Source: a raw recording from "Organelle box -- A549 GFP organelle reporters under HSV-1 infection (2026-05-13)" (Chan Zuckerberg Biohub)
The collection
Live A549 human lung adenocarcinoma cells, each well carrying one GFP-tagged organelle marker, were left uninfected or infected with mCherry-tagged herpes simplex virus 1 (HSV-1) at MOI 3 and imaged on a spinning-disk confocal. For this marker there are 16 infected fields (well C4) and 9 uninfected fields (well D4). Fields of one well may overlap and are not independent replicates.

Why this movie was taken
It is one infected field of the EEA1 set; nobody chose it for what it shows. Top left: GFP-tagged EEA1, a marker for early endosomes, as a maximum projection that may not span the whole cell depth. Top right: label-free phase reconstructed from brightfield, one plane. Bottom left: the virus's mCherry, which fills infected cells, one plane. Bottom right: Hoechst (DNA), one plane. There are 8 frames, at 0, 3, 6, 9, 12, 15, 18 and 21 h after virus was added; 0.352 µm per pixel. Cells can move, divide or detach unseen between frames. Fluorescence is shown at fixed contrast with gamma 0.7; the brightest parts can saturate. Bleaching, drift and focus were not corrected.

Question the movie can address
Do the EEA1 signal, cell shape, nuclear DNA stain and viral mCherry change over 21 h after virus addition, and if so, when and in which cells?

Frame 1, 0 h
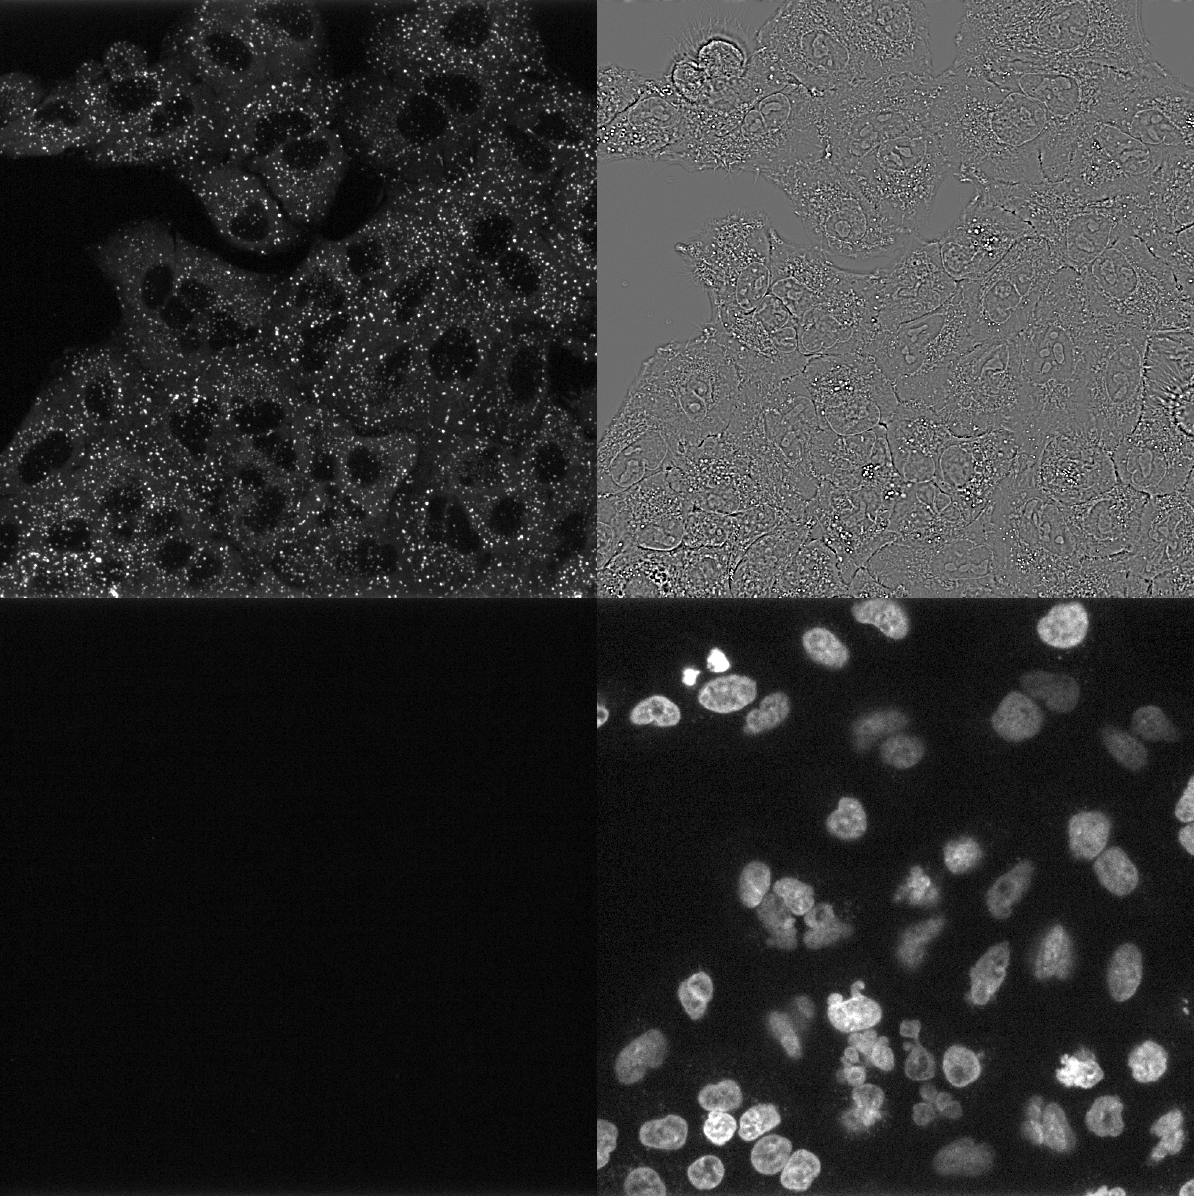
These A549 lung epithelial cells are at baseline: their endocytic system is running, and no viral expression is detectable. EEA1 is a tether that binds Rab5 and the lipid PI3P on early endosomes, helping incoming vesicles fuse before cargo is recycled or sent for degradation. Here it marks many separate puncta scattered through the cytoplasm, over a dimmer haze that is probably unbound cytosolic EEA1, and it is excluded from nuclei. Signal varies somewhat between cells.

The cells form a flat, adherent sheet with open space along one edge, and phase shows intact borders and nucleoli. Hoechst shows mostly oval, textured nuclei, but several are already lobed or broken into small bodies, so irregular nuclei cannot later be attributed to HSV-1 by shape alone. Near the free edge two rounded, unequal cells sit pressed together, each with one compact, bright DNA mass. Such a pair fits the end of a division better than death, though death is not excluded.

The mCherry channel is essentially empty, as expected when virus has just been added: in other work, HSV-1 must enter by membrane fusion or endocytosis, deliver its genome to the nucleus and express its genes before a reporter accumulates. The experiment asks whether early endosomes, cell shape and chromatin then change, and whether they do so in the mCherry-positive cells.

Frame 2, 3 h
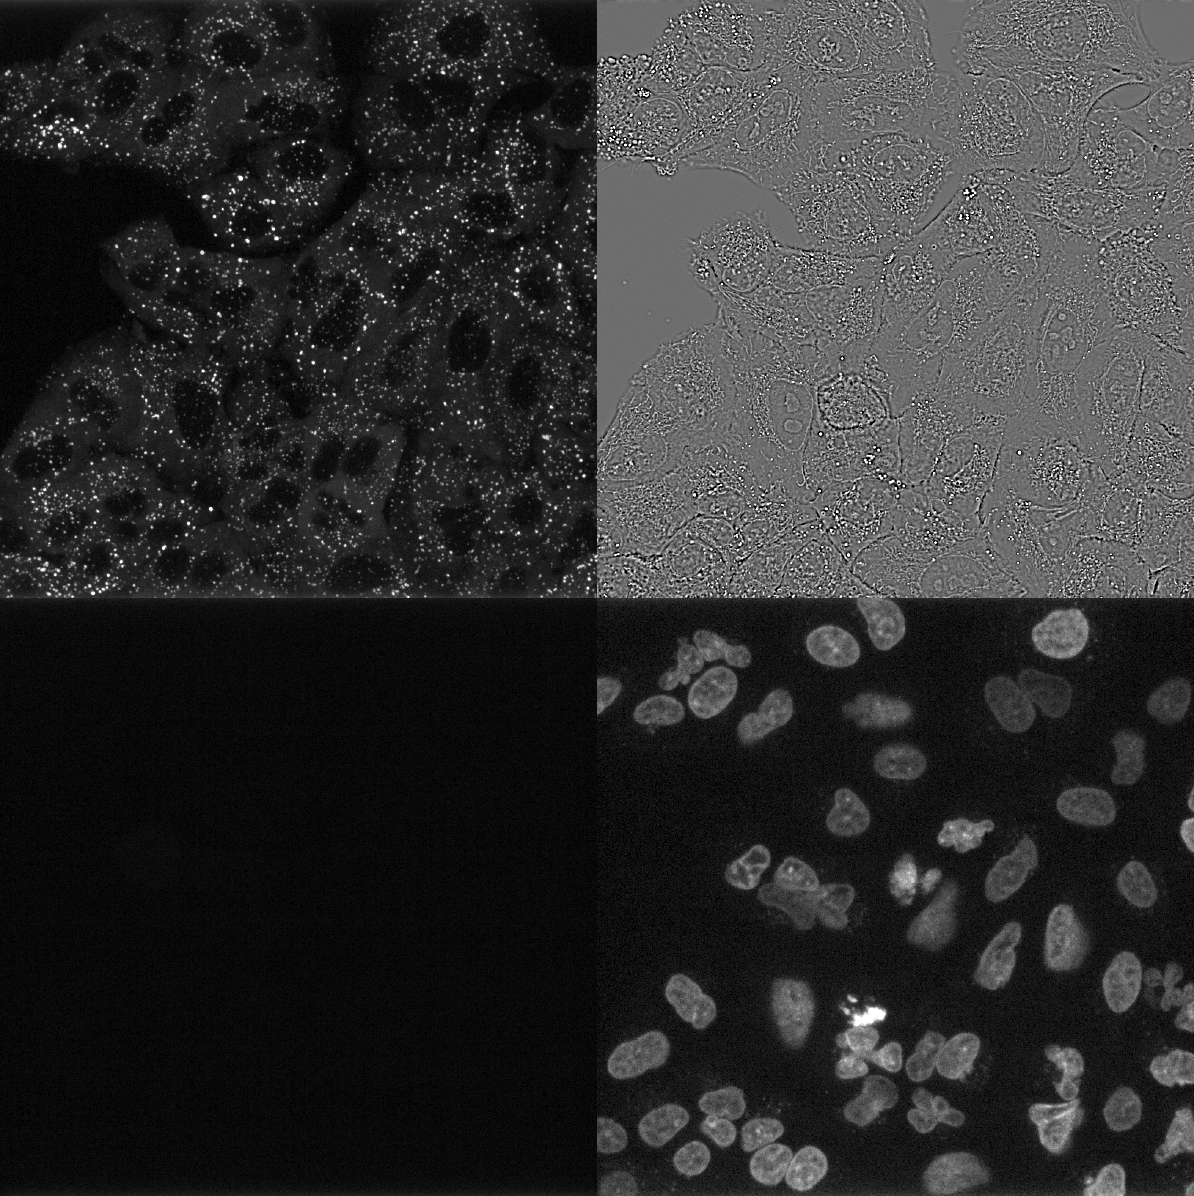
Most cells are still in the period before visible viral expression, but one cell at the free edge already looks infected. A faint mCherry haze, just above background, fills it, and its nucleus, solid at 0 h, now has a Hoechst rim around a dark interior. Either sign alone would be weak; together they suggest an early viral replication compartment displacing host chromatin. In other work, large compartments form from about 4 h in Vero cells [PMC6832731], so this would be a fast cell.

Elsewhere the changes look like ordinary cell behaviour. The rounded pair at the edge has flattened into cells with two clusters of lobed, decondensed nuclei, so late division is now likelier than death, probably with faulty chromosome segregation. Deeper in the sheet, a blebbed nucleus appears replaced by a very bright, condensed mass with scattered fragments inside a rounded cell: mitosis with misaligned chromosomes, or early apoptosis.

EEA1 endosomes remain punctate, but the cytosolic haze is dimmer and larger, brighter puncta gather in a few edge cells. That may reflect endosome fusion or clustering, though without mCherry there it cannot be tied to virus. EEA1 haze also dims in uninfected fields over this interval, as Hoechst does in most of them, so bleaching or focus probably explains much of the general loss.

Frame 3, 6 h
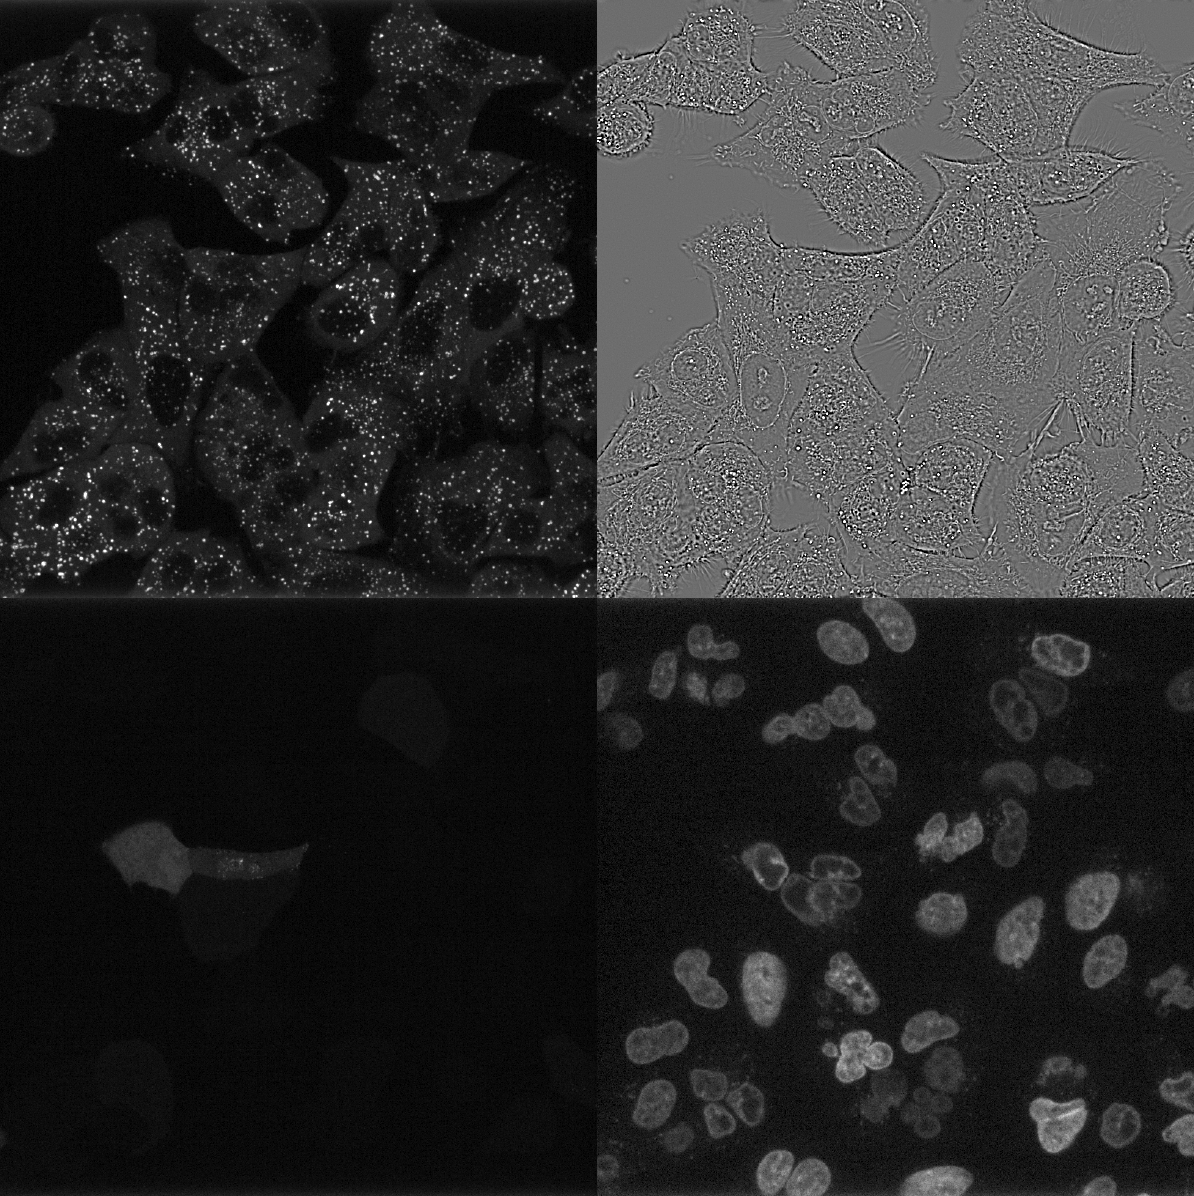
Viral expression is now detectable in a minority of cells, and it starts unevenly. mCherry is strongest in the free-edge cell that carried the haze and hollow nucleus at 3 h, so that cell was an early starter. Its slender neighbour is also clearly positive and already holds mCherry puncta beside its nucleus, and a few other cells are faint. Differences in viral dose or in the timing of entry could explain the spread; in other work, onset varies by more than 3 h between cells infected together [PMC5671993].

Nuclei in the brightest cells, and in several faint ones, show a Hoechst rim around a darker interior. This fits viral replication compartments displacing host chromatin. One strongly rimmed nucleus lies in a cell with only a trace of mCherry, so the nuclear change may precede reporter build-up.

The sheet has opened as cells retract, leaving gaps and thin retraction fibres. Many retracting cells lack visible mCherry. Uninfected sheets hold or gain area over the same interval, which favours early infection or exposure to the inoculum over culture or imaging stress.

EEA1 endosomes persist as puncta, with fewer bright ones in the mCherry-positive edge group than at 3 h. The condensed mass is gone, with a flattened cell and a lumpy nucleus nearby, favouring abnormal mitosis over apoptosis.

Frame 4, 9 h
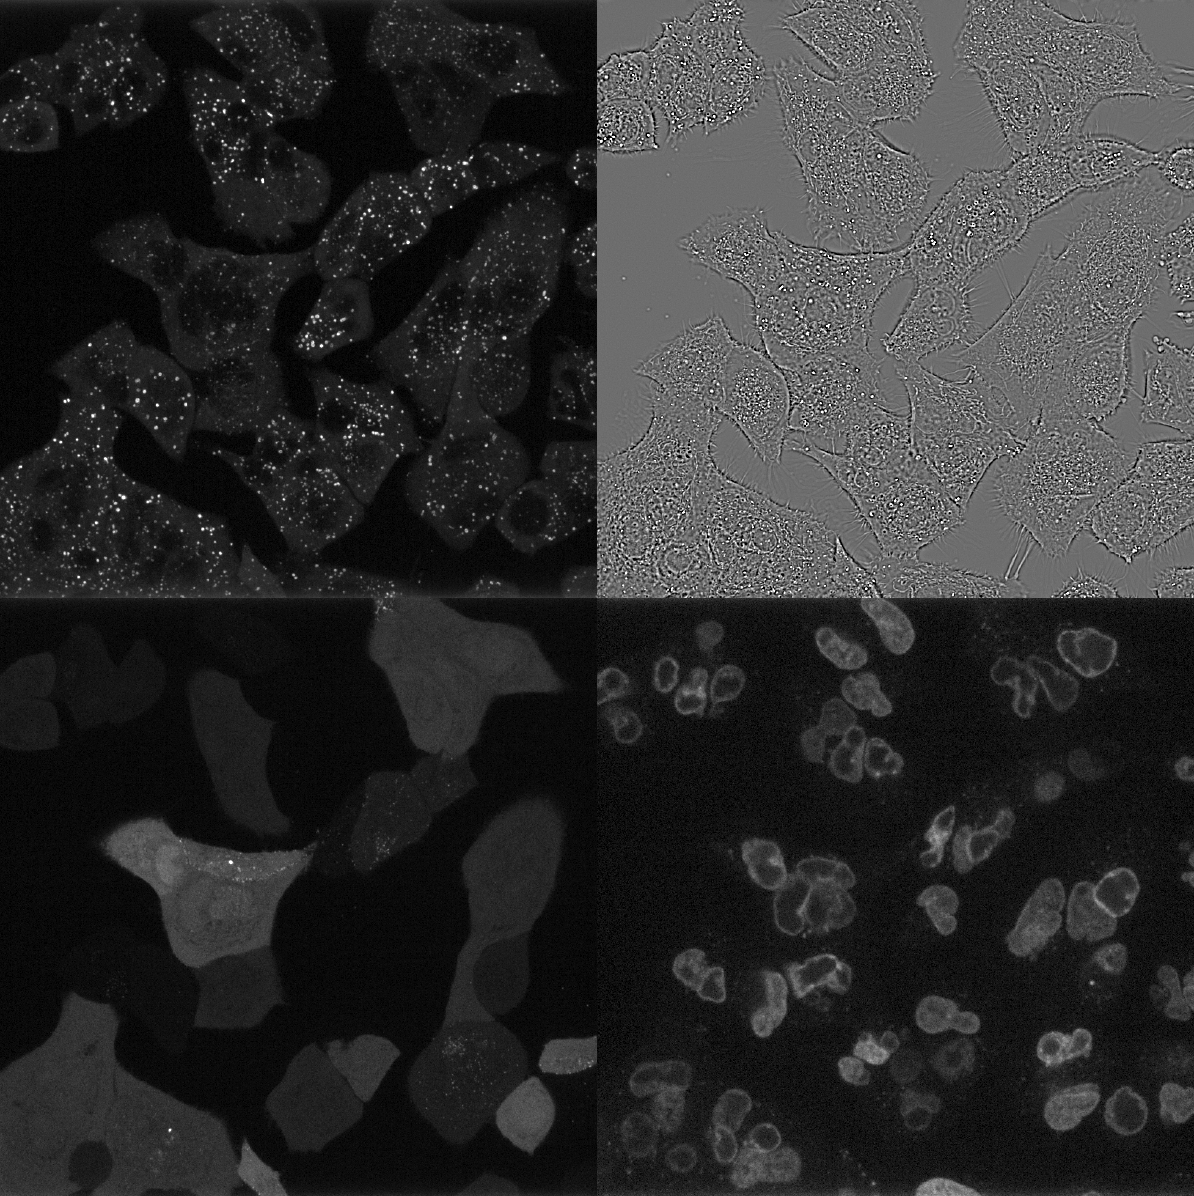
Infection has gone from a few cells to most of the sheet, with mCherry now in most cells at widely different levels. At MOI 3, most cells should receive virus at the start, so this near-simultaneous rise probably reflects varied delays after the initial entry more than spread between neighbours. Faint cells at 6 h, including the one below the bright free-edge pair, are now clearly positive. mCherry puncta, seen in one cell at 6 h, now appear faintly in several, including the chain of elongated cells, some of them still dim; these may be early assembly sites or aggregates.

Many nuclei now have a Hoechst rim around a dark interior, including some in weakly mCherry-positive cells. That strengthens the case for replication compartments pushing host chromatin outward, perhaps before reporter builds up.

Cells have retracted into islands with wider gaps. Many that were retracting without mCherry at 6 h are now positive, favouring early infection over general stress. Two multinucleate patches have nearly even mCherry, which might indicate cell fusion, but their membranes are unresolved.

EEA1 puncta are dim in the brightest mCherry cluster yet plentiful in a large positive patch, so endosome loss does not simply follow reporter level.

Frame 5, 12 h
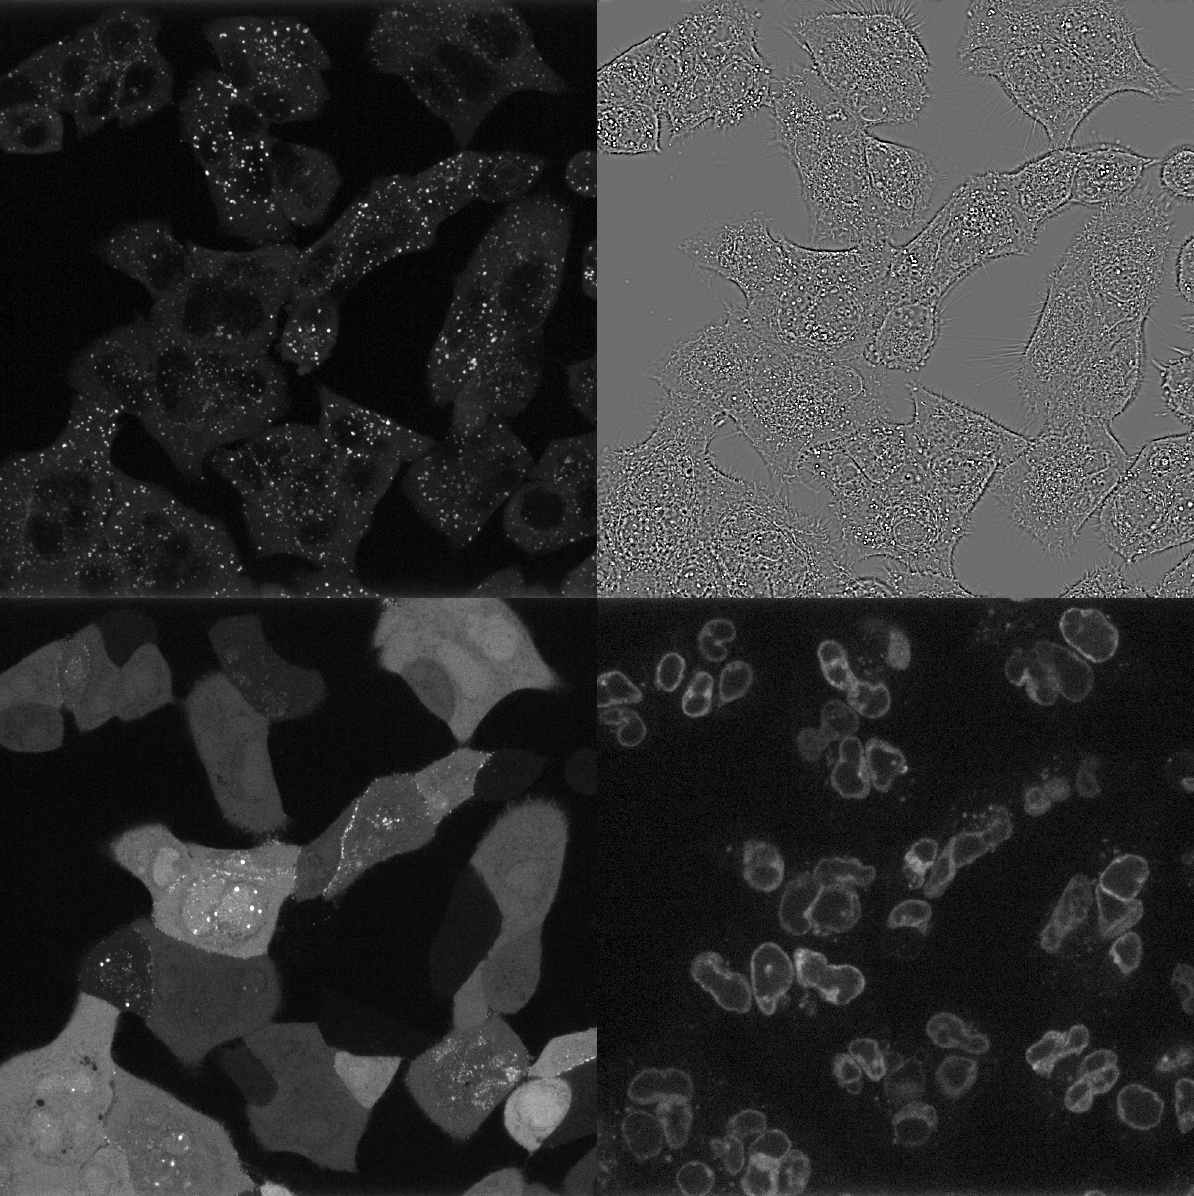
Infection has moved into a later, high-expression phase. mCherry rises in nearly every positive cell, and lagging cells, such as the group by the free edge, are now clearly positive. mCherry puncta seen faintly at 9 h are now bright around nuclei and along some cell-cell contacts. In other epithelia, HSV-1 is enveloped in the cytoplasm and sends virions to cell junctions [PMC8704881], so these may be assembly sites or virions; reporter aggregates or lysosomes are alternatives.

Rimmed, hollow nuclei are now the majority, consistent with expanding replication compartments.

EEA1 puncta have dimmed in the large multinucleate patch as its mCherry climbed, suggesting endosome loss may lag expression. Uninfected fields keep their puncta over this interval and some moderately positive cells keep bright ones, so bleaching is not the main cause. In the brightest binucleate cell the scattered puncta are sparse, but a small EEA1 cluster sits beside the nuclei, so endosomes there may be gathering as well as fading.

Sharp mCherry steps between neighbours, now including steps within both multinucleate patches, weaken my 9 h suggestion of fusion. Cells remain attached, and some have re-spread and closed a gap, so retraction is not one-way.

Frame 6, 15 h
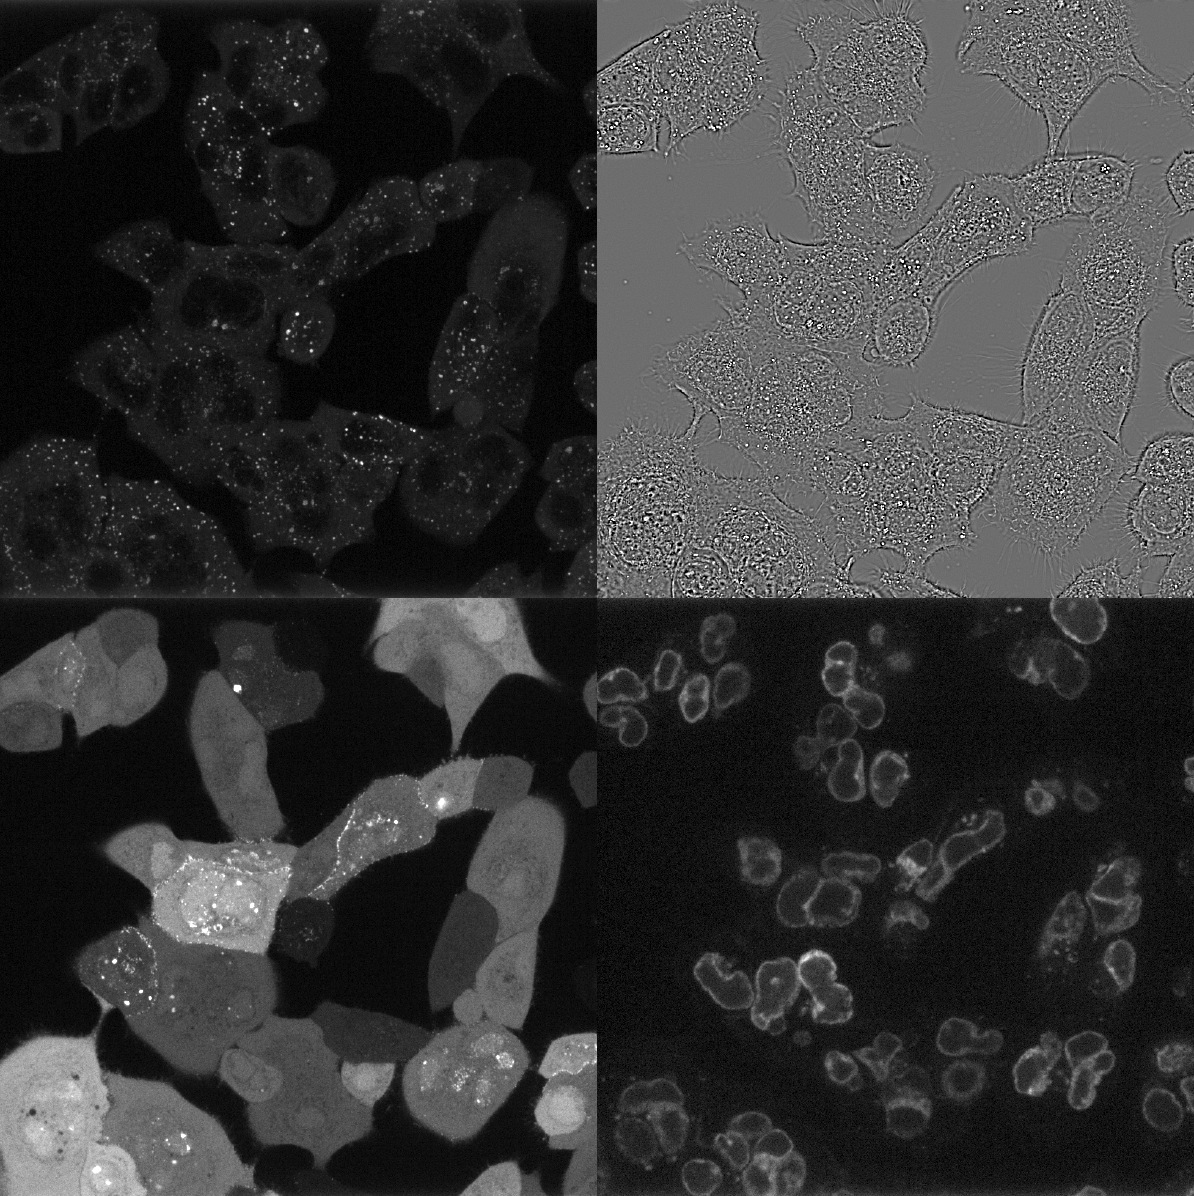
Infected cells now appear to be in a late phase, with probable virus assembly and delivery to cell contacts. mCherry puncta form more continuous beaded lines around the brightest binucleate cell and its neighbours, while larger clusters collect around their nuclei. This strengthens the assembly and junctional-trafficking reading, although aggregates or lysosomes could still explain the largest bodies. Two laggards, the small rounded cell beside the elongated cell and a flat cell below the central gap that was barely above background at 12 h, are now weakly positive; slow expression or later spread from neighbours could account for them.

EEA1 endosomes fade unevenly and change place. In the tall right-hand group, the more mCherry-positive upper cell has lost about three-quarters of its detectable puncta since 12 h, and the rest cluster around its nucleus; its dimmer neighbour keeps its puncta. That contrast argues against bleaching and suggests tether loss together with inward redistribution. In infected fibroblasts, early endosomes gather beside the nucleus around the compartment where viral glycoprotein accumulates [PMC7948757]. Yet the strongly positive cells at the lower left retain many small puncta, so reporter level does not predict the loss.

Hollow, rimmed nuclei persist, and most cells remain attached. Sharp mCherry boundaries continue to argue against widespread fusion.

